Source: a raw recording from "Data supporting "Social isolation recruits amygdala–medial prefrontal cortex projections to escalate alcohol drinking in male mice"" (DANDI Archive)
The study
The authors image neurons of the basolateral amygdala or medial prefrontal cortex in male mice, before or during social isolation, in a cued two-bottle drinking task or a resident-intruder test. They ask how isolation and the amygdala-prefrontal pathway affect alcohol drinking and neural responses to alcohol and social contact.

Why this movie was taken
It is one of many recordings, not chosen for what it shows. A freely moving, socially isolated male mouse (Cohort13b-M1-2) has 10% sucrose and water available, without optogenetic stimulation. Prelimbic neurons with GCaMP7f (brighter when active) are filmed by one-photon miniscope through a GRIN lens. Left: background-filtered fluorescence. Right: rise above each pixel's 25th percentile in the clip, a difference, not dF/F. The clip runs 0 to 59.7 s, 200 frames, about 0.3 s each (six raw frames averaged; 20 Hz is inferred, so times depend on it). Cue light at 9.8 s (trial 1 of 30); sucrose licks 16.3 to 42.8 s and 45.0 to 59.7 s; no water licks. No scale; no motion or bleaching correction was added; the picture may be rotated or mirrored. Averaging hides responses to single licks.

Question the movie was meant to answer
Does activity of prelimbic neurons change around the cue or sucrose licking, and if so in which cells and when?

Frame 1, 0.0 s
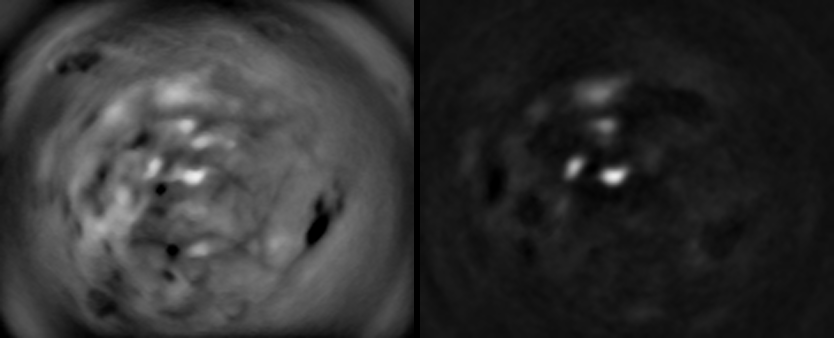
The prelimbic cortex, a medial prefrontal area, contains excitatory pyramidal neurons that exchange signals with the basolateral amygdala and other regions, along with local inhibitory interneurons that restrain them. When a neuron fires, calcium enters through voltage-gated channels and binds GCaMP7f, which brightens within tens to hundreds of milliseconds and fades more slowly as calcium is pumped out. Each signal therefore reports recent spiking. In other rodent work, separate prelimbic subsets respond to reward cues, approach and consumption, some by increasing activity and others by decreasing it. Here the test is whether a cue, and then sucrose licking, changes which cells are active in this isolated mouse.

The cue is still almost 10 s away, so this activity is spontaneous or tied to unrecorded behaviour. It is sparse: two neighbouring compact sources, probably somata, stand well above their own low level, a third nearby is moderately raised, and a broader, blurred patch beyond it probably comes from out-of-focus cells or neuropil. Several other bright sources in the filtered view show little rise, so their brightness reflects resting fluorescence or steady activity rather than a transient now. The sharply dark gaps are probably blood vessels, which absorb light. One frame cannot show whether the active cells are rising or decaying.

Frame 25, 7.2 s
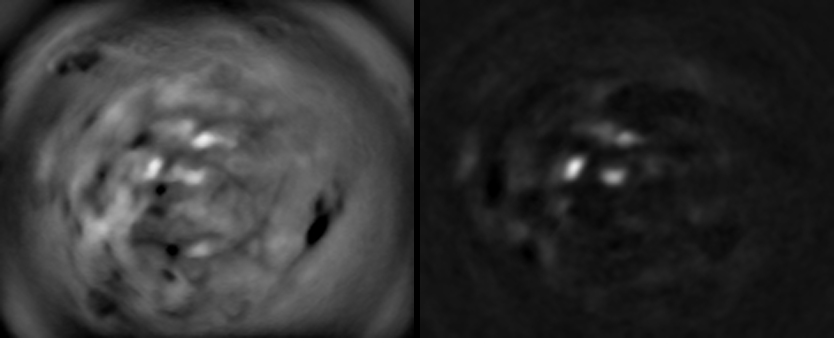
The prelimbic neurons keep changing activity before any cue, each on its own schedule. Of the two strongest cells, one dims slightly by 1.2 s, brightens sharply by 2.4 s, peaks at about 3.6 to 4.8 s and then partly declines. Its neighbour is already high at the start, stays high through 4.8 s and drops clearly by 7.2 s. GCaMP7f usually fades within about a second or less after a brief burst, so elevation lasting several seconds probably means repeated spiking, with the later fall marking less firing as calcium is cleared.

The broad patch fades steadily from the start, so it was decaying from earlier activity. By 7.2 s another source, beside the moderately raised third one, has brightened. These staggered changes argue against whole-field motion or illumination as the cause. Shared input may still link the two strong cells, whose high periods overlap. This ongoing turnover is the baseline that any cue response must exceed.

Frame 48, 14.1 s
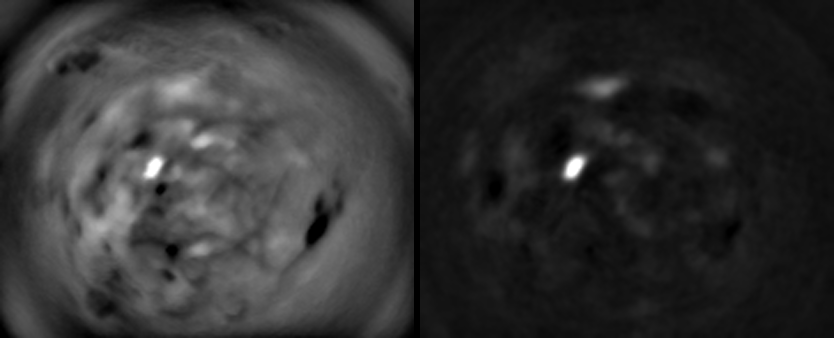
The prelimbic neurons show no prompt shared response to the cue at 9.8 s. By 10.8 s the two strongest cells and the third source beside them are still fading, continuing a decline that began before the light. Dwindling spiking or slow calcium clearance from strongly loaded cells could each cause this smooth fall, and fluorescence alone cannot separate them. Two weaker sources rose by 8.4 s, so the cue did not start them; the more diffuse one brightens again by about 9.9 to 10.2 s, close enough to the light for a weak link, but its earlier rise makes chance equally likely.

Activity then becomes concentrated in fewer cells. The more strongly active of the pair turns upward at 11.7 s, about two seconds after the cue, climbs sharply by 12.3 s, dips, and rises again to its highest at 14.1 s, which suggests two episodes of spiking. Its neighbour sinks to near its low level. A broad, blurred patch, probably out-of-focus cells or neuropil, starts up almost together with it by about 12 s and strengthens, so the two may share input. Opposite changes in adjacent cells argue against motion as the main cause.

This rise precedes the first lick at 16.3 s by over four seconds, so drinking cannot have caused it. Delayed cue processing, approach or anticipation could, but this cell also surged before the cue, so one trial cannot exclude coincidence.

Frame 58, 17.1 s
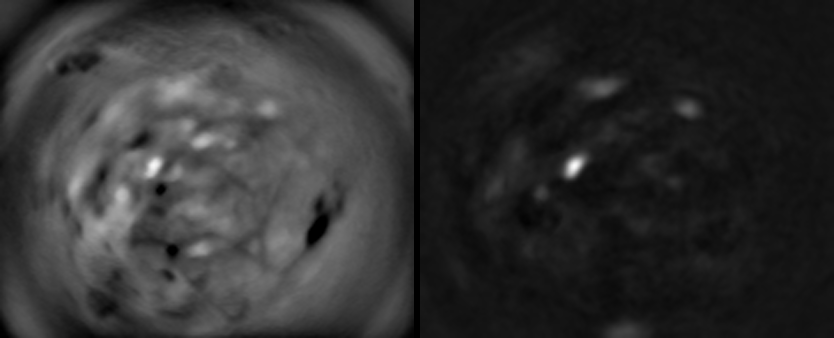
As the mouse starts drinking, the active set of prelimbic cells begins to change. The dominant cell and the broad, blurred patch fade gradually from about 15 s, before the first lick at 16.3 s, and show no obvious break in that decline once licking starts, so licking did not start it. Dwindling spiking or slow calcium clearance could produce it. Both remain raised at 17.1 s.

Between 16.5 and 17.1 s, three previously quiet sources start to brighten almost together: a compact one, a smaller and weaker one on the far side of the dominant cell, and an elongated one toward the field edge. Their abrupt onset fits spiking that has just begun to load GCaMP7f with calcium. Arriving within 0.8 s of the first lick, they could reflect tongue movement, sucrose taste or reward contact, or simply the ongoing turnover. In rats, many medial prefrontal neurons change firing as licking begins (PMC3622888). The tissue barely shifts at this moment, so movement is an unlikely cause.

A diffuse signal at the field edge is already emerging by 15.6 s, so licking did not start it; approach is possible.

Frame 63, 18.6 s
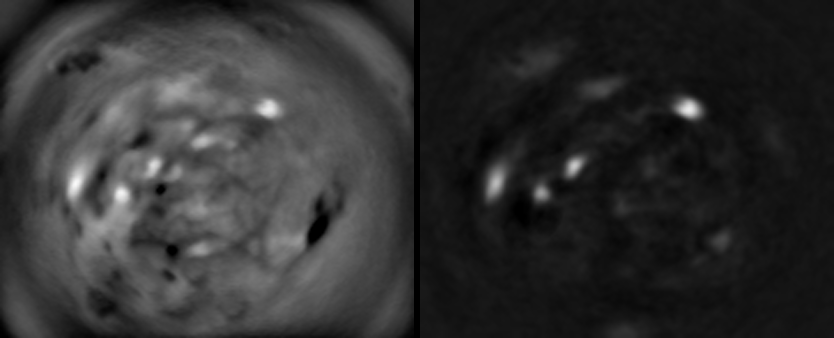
The active set of prelimbic cells turns over during the first two seconds of drinking. The compact, smaller and elongated sources that appeared around lick onset keep strengthening, the elongated one climbing sharply. Meanwhile the previously dominant cell continues its slow fade, the broad patch weakens, and the field-edge signal that preceded licking subsides while another diffuse signal grows faintly near the opposite edge. A faint source near the large vessel emerges by 18.3 s.

The climbs last over a second, longer than GCaMP7f needs to report one burst, so these neurons are probably firing repeatedly while calcium accumulates. The smaller source levels off by about 18.3 s, while the other two are still rising at 18.6 s.

Three separated cells rising together suggests shared input, perhaps linked to taste, licking movements or reward. The vessels hold position and neighbouring cells change oppositely, which argues against motion. With one bout so far, coincidence remains possible.

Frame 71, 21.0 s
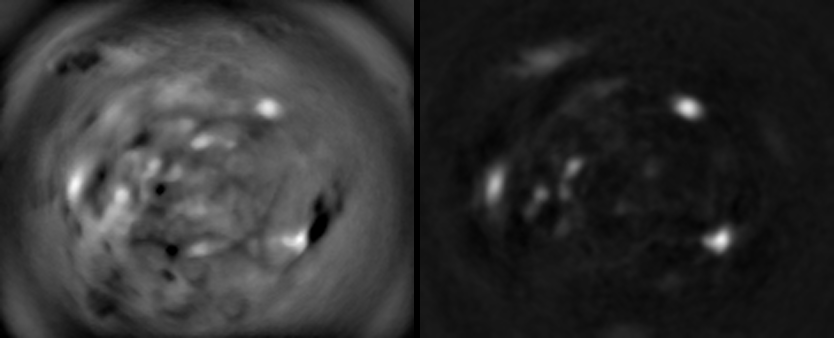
During continued drinking, prelimbic activity passes to a cell beside the large vessel. Faint at 18.6 s, it brightens steadily through 21.0 s, a climb that probably reflects sustained or accelerating spiking rather than one burst. The vessel keeps its outline, so a change in blood absorption is a less likely cause, though not excluded.

The cells recruited near lick onset now diverge. The strong compact one climbs to about 19.8 to 20.1 s, then eases slightly; the elongated one stays high but drifts down; the smaller one weakens. The formerly dominant cell keeps fading. Since licking continues, these differences suggest separate time courses of input, adaptation or inhibition, and weaken the case for one shared drive lasting through the bout.

By 20.7 to 21.0 s, weak sources appear around the dominant cell, and a diffuse signal strengthens near the field edge opposite the one that preceded licking, which keeps fading. These could be new activity, although slight movement could contribute to the weakest. The vessel-side cell rises about two seconds into drinking, which fits consumption or ongoing turnover better than a response to first contact.

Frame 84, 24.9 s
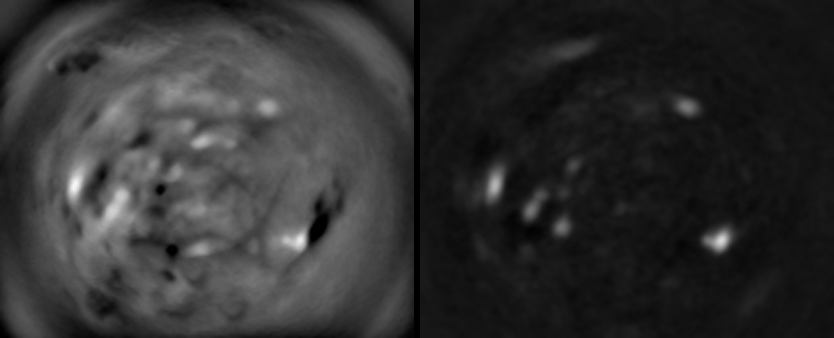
Prelimbic activity keeps turning over while the mouse drinks, with different cells rising, peaking or fading under the same behaviour. The strong compact cell recruited near lick onset fades steadily throughout. The vessel-side cell peaks near 22 s and then declines more slowly, losing about a fifth of its rise by 24.9 s. Such smooth falls can come from dwindling spiking or slow calcium clearance, so continued firing cannot be read from the fading cells.

In the cluster around the formerly dominant cell, itself still fading, one source strengthens until about 22.5 s and then declines. A neighbouring source becomes distinct between 23.4 and 23.7 s and persists to 24.9 s, fitting newly increased spiking about seven seconds after the first lick. Its late onset argues against a response to first sucrose contact. A diffuse signal near the field edge peaks at about 23 s, probably from out-of-focus cells or neuropil.

The elongated source falls until about 22.5 to 22.8 s, then climbs again by 24.3 s. The tissue hardly moves over these seconds, so this probably marks a new episode of spiking, although a diffuse neighbour beside it may contribute.

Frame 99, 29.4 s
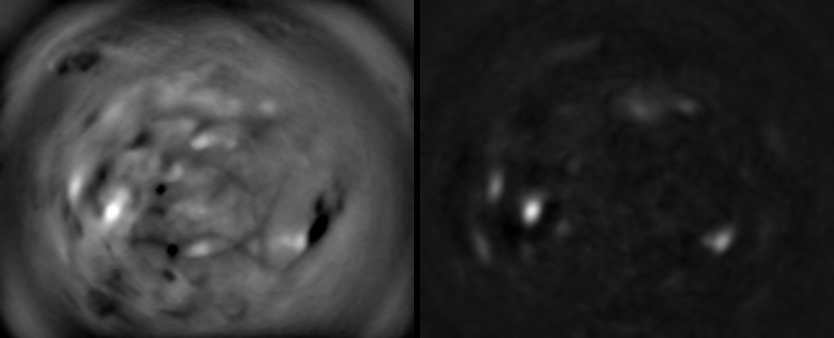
About eight to thirteen seconds into drinking, prelimbic activity narrows again to one cell while most cells active at 24.9 s wane. In the cluster beside the elongated source, the cell that rose near 22 s dims slightly until about 26.4 s, climbs clearly by 27.0 s and peaks at 27.9 to 28.8 s before easing. Such a climb probably reflects a new episode of repeated spiking. The cue and first lick are long past, so neither is likely to be the direct trigger.

The elongated, vessel-side and strong compact cells all fade smoothly, through dwindling spiking, slow calcium clearance or both. A nearby cluster source also fades. The background filter darkens the bright cell's surroundings, but that decline began before its surge, so filtering or local inhibition from this surge cannot have started it.

Beside the compact cell, a diffuse patch that was already building strengthens further, probably from out-of-focus cells or neuropil, and a narrow source near the field edge rises weakly between about 25 and 26 s. Opposite changes during uninterrupted licking suggest that licking alone does not set each cell's activity; changing internal state or ongoing network turnover could contribute.

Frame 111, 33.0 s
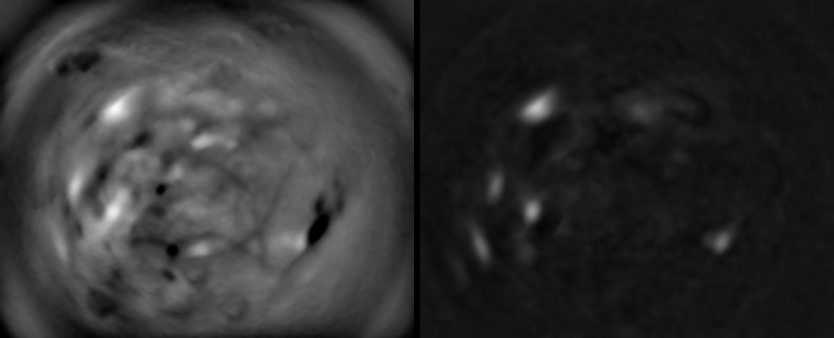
During continued sucrose licking, prelimbic activity passes to a different cell. A source that was quiet at 29.4 s emerges faintly by about 30.6 s, is distinct by 31.2 s and climbs through 33.0 s to become the brightest. A rise lasting about two seconds probably reflects repeated, building spiking rather than one burst. Its blurred outline suggests that the cell lies slightly out of focus or overlaps a neighbour.

The previously dominant cell had already begun a smooth fade, so the newcomer's activity did not start its decline. A narrow source near the field edge strengthens until about 31.5 s and stays raised, while the compact and vessel-side cells keep waning and the diffuse patch weakens slightly after about 31.5 s. The elongated cell fades until about 32.4 s and then begins to brighten again by 33.0 s while the tissue stays still, so it is probably starting another episode of spiking.

Recruitment about 14 s into drinking is too late for a simple response to first sucrose contact. It fits evolving consumption or internal state, or ongoing turnover like that seen before the cue.

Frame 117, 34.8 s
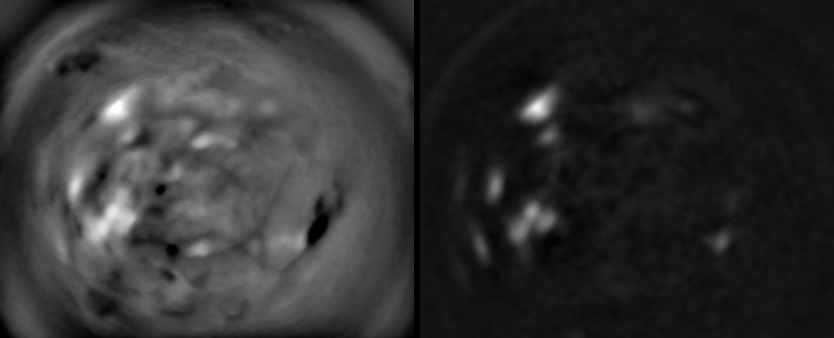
Eighteen seconds into drinking, prelimbic activity widens again as neighbouring neurons join in one after another. In the cluster beside the elongated cell, a source flanking the fading, formerly dominant cell is faint at 33.3 s, climbs through about 34.2 s and then levels off. A second source, on the opposite flank, emerges only around 34.2 s and brightens quickly by 34.8 s, where the signal had been unusually low. The staggered onsets, about a second apart, fit separate spike episodes in adjacent cells, perhaps through local excitation or shared input reaching them at different times. The cell between them does not brighten until 34.8 s, so scattered light from it cannot explain both.

The brightest cell gains a little more, probably from continued spiking, and a weaker source beside it grows from about 33.9 s. The elongated cell climbs until about 34.2 s and then eases. The vessel-side and narrow edge sources fade. Licking continues throughout, so this recruitment does not mark a new bout.

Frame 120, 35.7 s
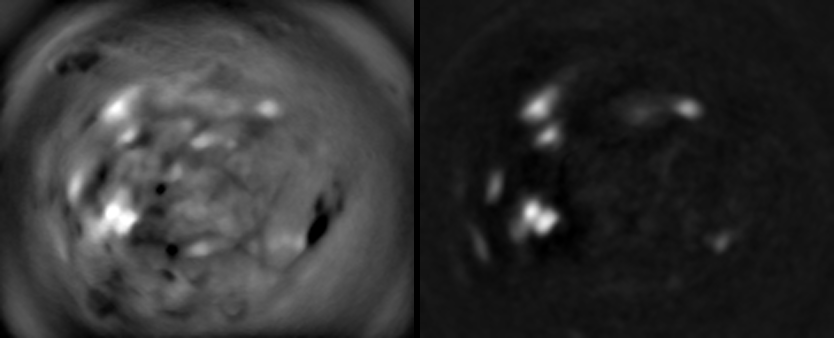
Prelimbic activity strengthens in several places at once while the mouse keeps drinking. In the cluster, two adjacent cells, one of them the late-recruited source, climb in step from 34.8 s and become the brightest in the field by 35.7 s. The third cell touching them fades, so neither scattered light nor movement of the whole cluster explains the rise. The pair probably fires repeatedly under shared input or local excitation.

Across the field, a compact source next to the diffuse patch is barely raised at 34.8 s, distinct by 35.1 s and clear by 35.7 s. It is probably the cell recruited near lick onset, now active again; if so, its earlier fade was a temporary drop in drive.

The weaker source beside the previously brightest cell also grows, while that cell eases. These near-simultaneous rises in separated cells hint at common drive, but continuous licking and 0.3 s averaging leave the trigger unknown.

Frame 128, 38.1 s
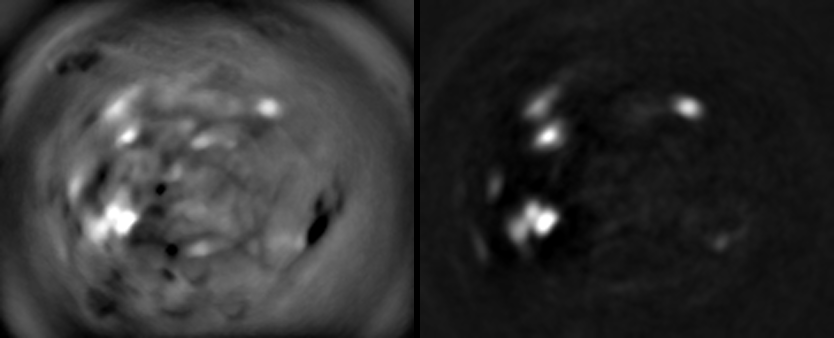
The paired prelimbic cells in the cluster stop acting together while drinking continues, which weakens my earlier suggestion that one input or local excitation holds them both up. One dims from 35.7 s to about 37.2 s, then rebounds sharply by 37.8 s to become the brightest at 38.1 s. The rebound probably marks a second, stronger spike episode. Its partner peaks at 36.0 s, eases to about 37.2 s and then merely stays level through the rebound. The third cluster cell brightens from 37.5 s in step with the rebounding one; because the partner does not rise, movement of the whole cluster is unlikely, but brief input to a subset could explain it.

Elsewhere, the source beside the previously dominant cell climbs until about 37.8 s, probably from repeated spiking, while that cell keeps fading. The compact cell peaks near 37 s and eases slightly, and the diffuse patch beside it wanes. Licking is uninterrupted, so it alone does not explain these changes.

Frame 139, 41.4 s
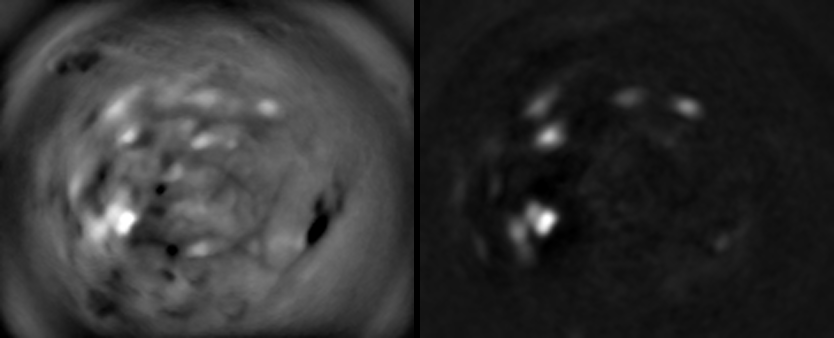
Prelimbic activity eases across most of the active cells while the mouse keeps drinking, and then a new source switches on. The rebounding cluster cell gains further until about 38.7 s, then dims gradually yet remains the brightest. The climb probably reflects repeated spiking. The display saturates over this cell, hiding that its fall begins by about 39 s; the smooth decline may be dwindling spiking or slow calcium clearance. Its former partner also dims, and a weak extension beside the third cluster cell grows by 40.2 s, perhaps a neighbouring cell.

The compact cell fades throughout, and the two neighbouring cells recruited after 30 s decline slowly. These declines precede the last lick of this bout at 42.8 s, so its end did not start them.

Between 40.8 and 41.4 s a source appears near the compact cell, where the diffuse patch had waned. Its quick onset suggests a cell beginning to spike, possibly one of those behind that patch, while the vessels hold position, making movement a less likely cause.

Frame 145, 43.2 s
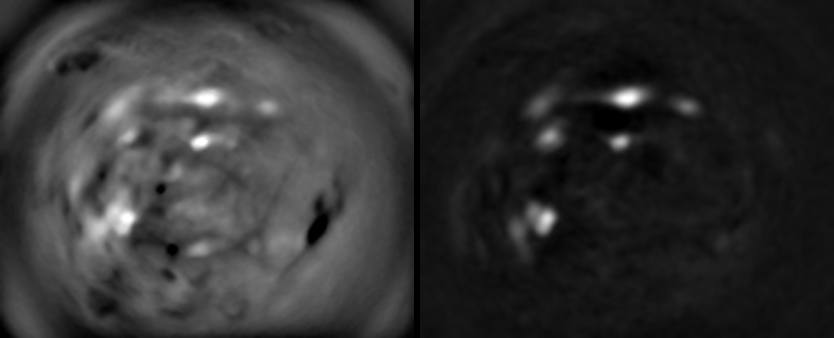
Prelimbic activity shifts to two cells as the drinking bout ends. The source that appeared near the compact cell climbs steadily from 41.4 s and becomes the brightest by 43.2 s. Nearly two seconds of growth suggests repeated, building spiking. A faint streak extends from it by 42.0 s, possibly a dendrite or out-of-focus neighbour.

A second cell, already visible by its resting fluorescence, switches on between 42.3 and 42.6 s, rises sharply by 42.9 s and gains only a little more by 43.2 s. This faster onset fits a short, intense spike episode. It lies close beside the spot of the source that brightened before the cue, near 6.6 s, and is probably a neighbour of it rather than the same cell. The dark zone between the two active cells deepens as they brighten, probably from background filtering rather than inhibition.

The first rise precedes the last lick at 42.8 s, so stopping did not cause it, though preparation to stop could contribute. The second also begins just before that lick, but too close to it to order the events firmly. The cluster, compact and previously recruited cells continue their earlier declines.

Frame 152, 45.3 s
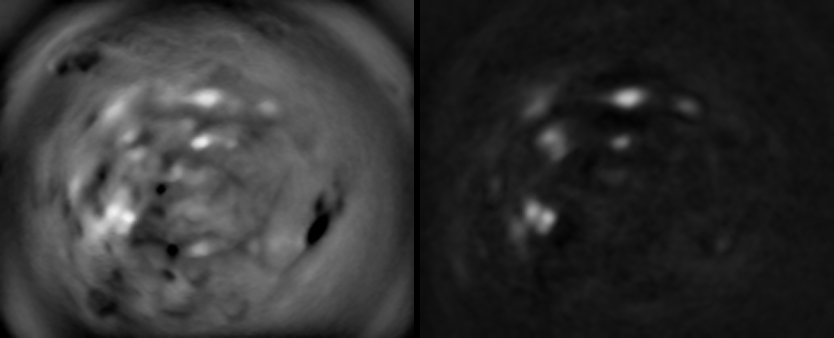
Prelimbic activity tapers in most cells during the roughly two-second pause in licking, while a few weaker sources switch on. The brightest cell stops climbing by about 43.5 s and fades slowly, and the second cell and the compact cell dim too. The loss resembles the smooth fading these neurons show during licking, so it does not reveal whether spiking stopped abruptly or dwindled when licking paused. The dark zone beside the brightest cell lightens as it fades, which supports background filtering over inhibition.

Beside one of the cells recruited after 30 s, a source emerges by 44.4 s and persists from 44.7 s, probably an adjacent neuron starting to fire. A faint source deeper in the field appears by 43.8 s, peaks near 44.1 s and weakens by 45.3 s; it lies where one of the two cells dominant before the cue was, so that neuron has probably fired again. Both begin before licking resumes at 45.0 s, so sucrose contact did not start them, although re-approach could contribute.

At 45.3 s one cluster cell brightens as its neighbour keeps dimming, so movement is less likely, and the elongated cell that joined in at the first lick onset begins to rise. Their timing fits renewed licking, but one frame cannot separate that from ongoing turnover.

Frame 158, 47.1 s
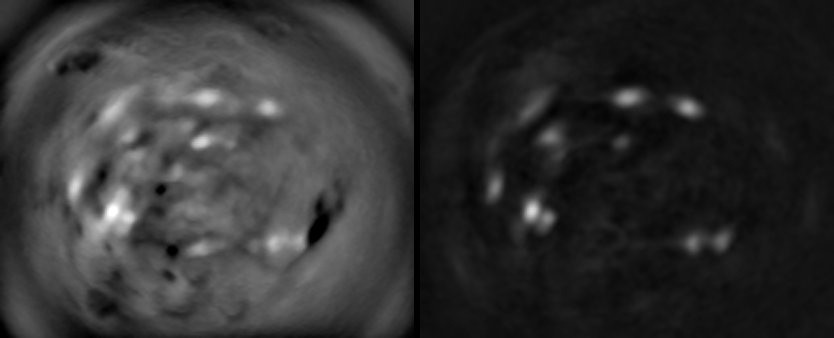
About two seconds after licking resumes, the prelimbic cells that joined in at the start of the first bout are active again. The elongated cell climbs from 45.3 s through 47.1 s. The compact cell, which had been fading, turns up from about 46.5 s and rises sharply by 47.1 s. The vessel-side cell emerges at about 46.5 s with a partner beside it that started slightly earlier, and both climb through 47.1 s. Climbs of this length suggest repeated spiking.

The return of three separated cells within two seconds of renewed licking makes a link to starting to drink more plausible than turnover alone, though two bouts cannot exclude chance. The order differs: the compact cell led with the elongated cell at first, but now starts about a second after it, with the vessel-side cell. In rats, many medial prefrontal neurons change firing around bouts of licks (PMC3622888). The tissue shifts too little to create these rises.

The cluster cell that was brightening at 45.3 s peaks at about 46.2 to 46.5 s while its neighbour dims, which confirms real activity. It had not risen at the first lick. The two cells that switched on near the last bout's end only keep fading.

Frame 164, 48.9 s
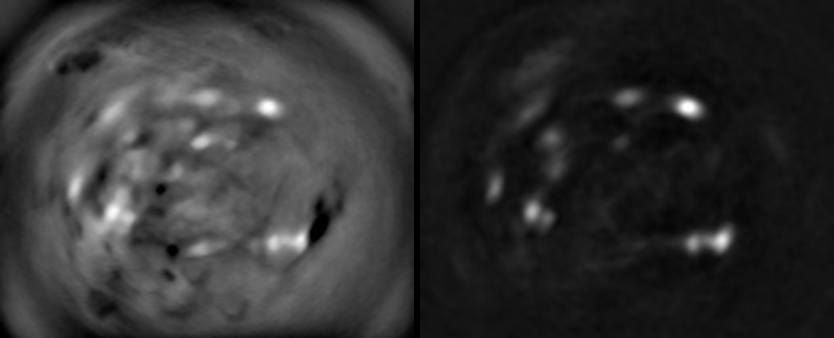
Two to four seconds after licking resumes, prelimbic activity concentrates in the compact cell and the vessel-side pair, while most other active cells taper. The compact cell, active near both lick onsets, climbs steeply from 47.1 s to about 48.3 s, becomes the brightest in the field and still gains slightly to 48.9 s. This fits repeated spiking; display saturation makes it look flat too early.

The two vessel-side cells now separate. The one touching the vessel brightens steadily through 48.9 s, whereas its partner dips slightly from about 47.4 to 48.0 s before rising. Different time courses in adjacent cells suggest separate spike trains rather than one shared drive or a shift of the vessel, although reduced blood absorption could still add to the nearer signal. Their continued rise keeps a link to consumption plausible.

The cluster cells fade, and the elongated cell levels off near 47.7 s. Farther along, a source emerges by about 47.7 s beside a dimming cell. A diffuse patch, probably out-of-focus cells or neuropil, is clear by 48.0 s where a similar faint patch grew early in the first bout. Both persist during uninterrupted licking, so turnover continues.

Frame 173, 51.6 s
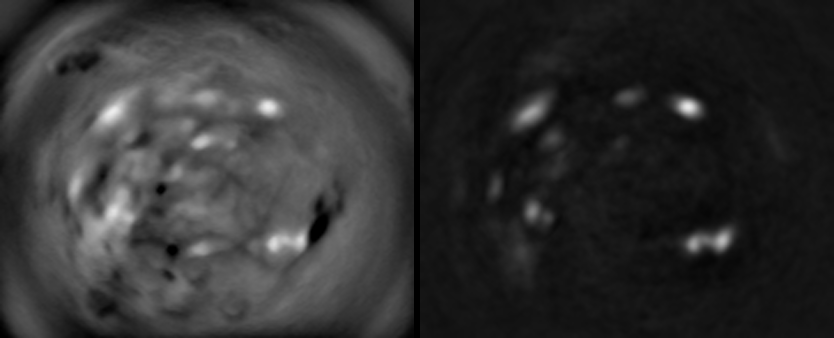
Five to six and a half seconds after licking resumes, one more prelimbic source becomes strongly active while most others fade. An elongated source beside the diffuse patch that appeared near 48 s is weak at 48.9 s, climbs clearly by 50.4 s and keeps brightening through 51.6 s. It overlaps the cell that dominated near 33 s but is centred slightly to one side, so it is probably a close neighbour. A rise lasting about two seconds probably reflects repeated, building spiking. The patch fades meanwhile, so stray light from it cannot explain the rise, and the vessels hold position, making movement a less likely cause.

The compact cell remains the brightest but eases after about 49.5 s. The vessel-side cell peaks near 49.2 s and its partner near 50.1 s, and each loses about a quarter by 51.6 s, so their strongest firing came within about five seconds of the renewed licking. The cluster cells, the elongated cell of the lick-onset group and several weaker sources fade gradually. Beyond the cluster, a diffuse signal emerges by 49.8 s and strengthens, probably from out-of-focus cells or neuropil.

The new source's late onset fits evolving consumption or ongoing turnover better than renewed sucrose contact.

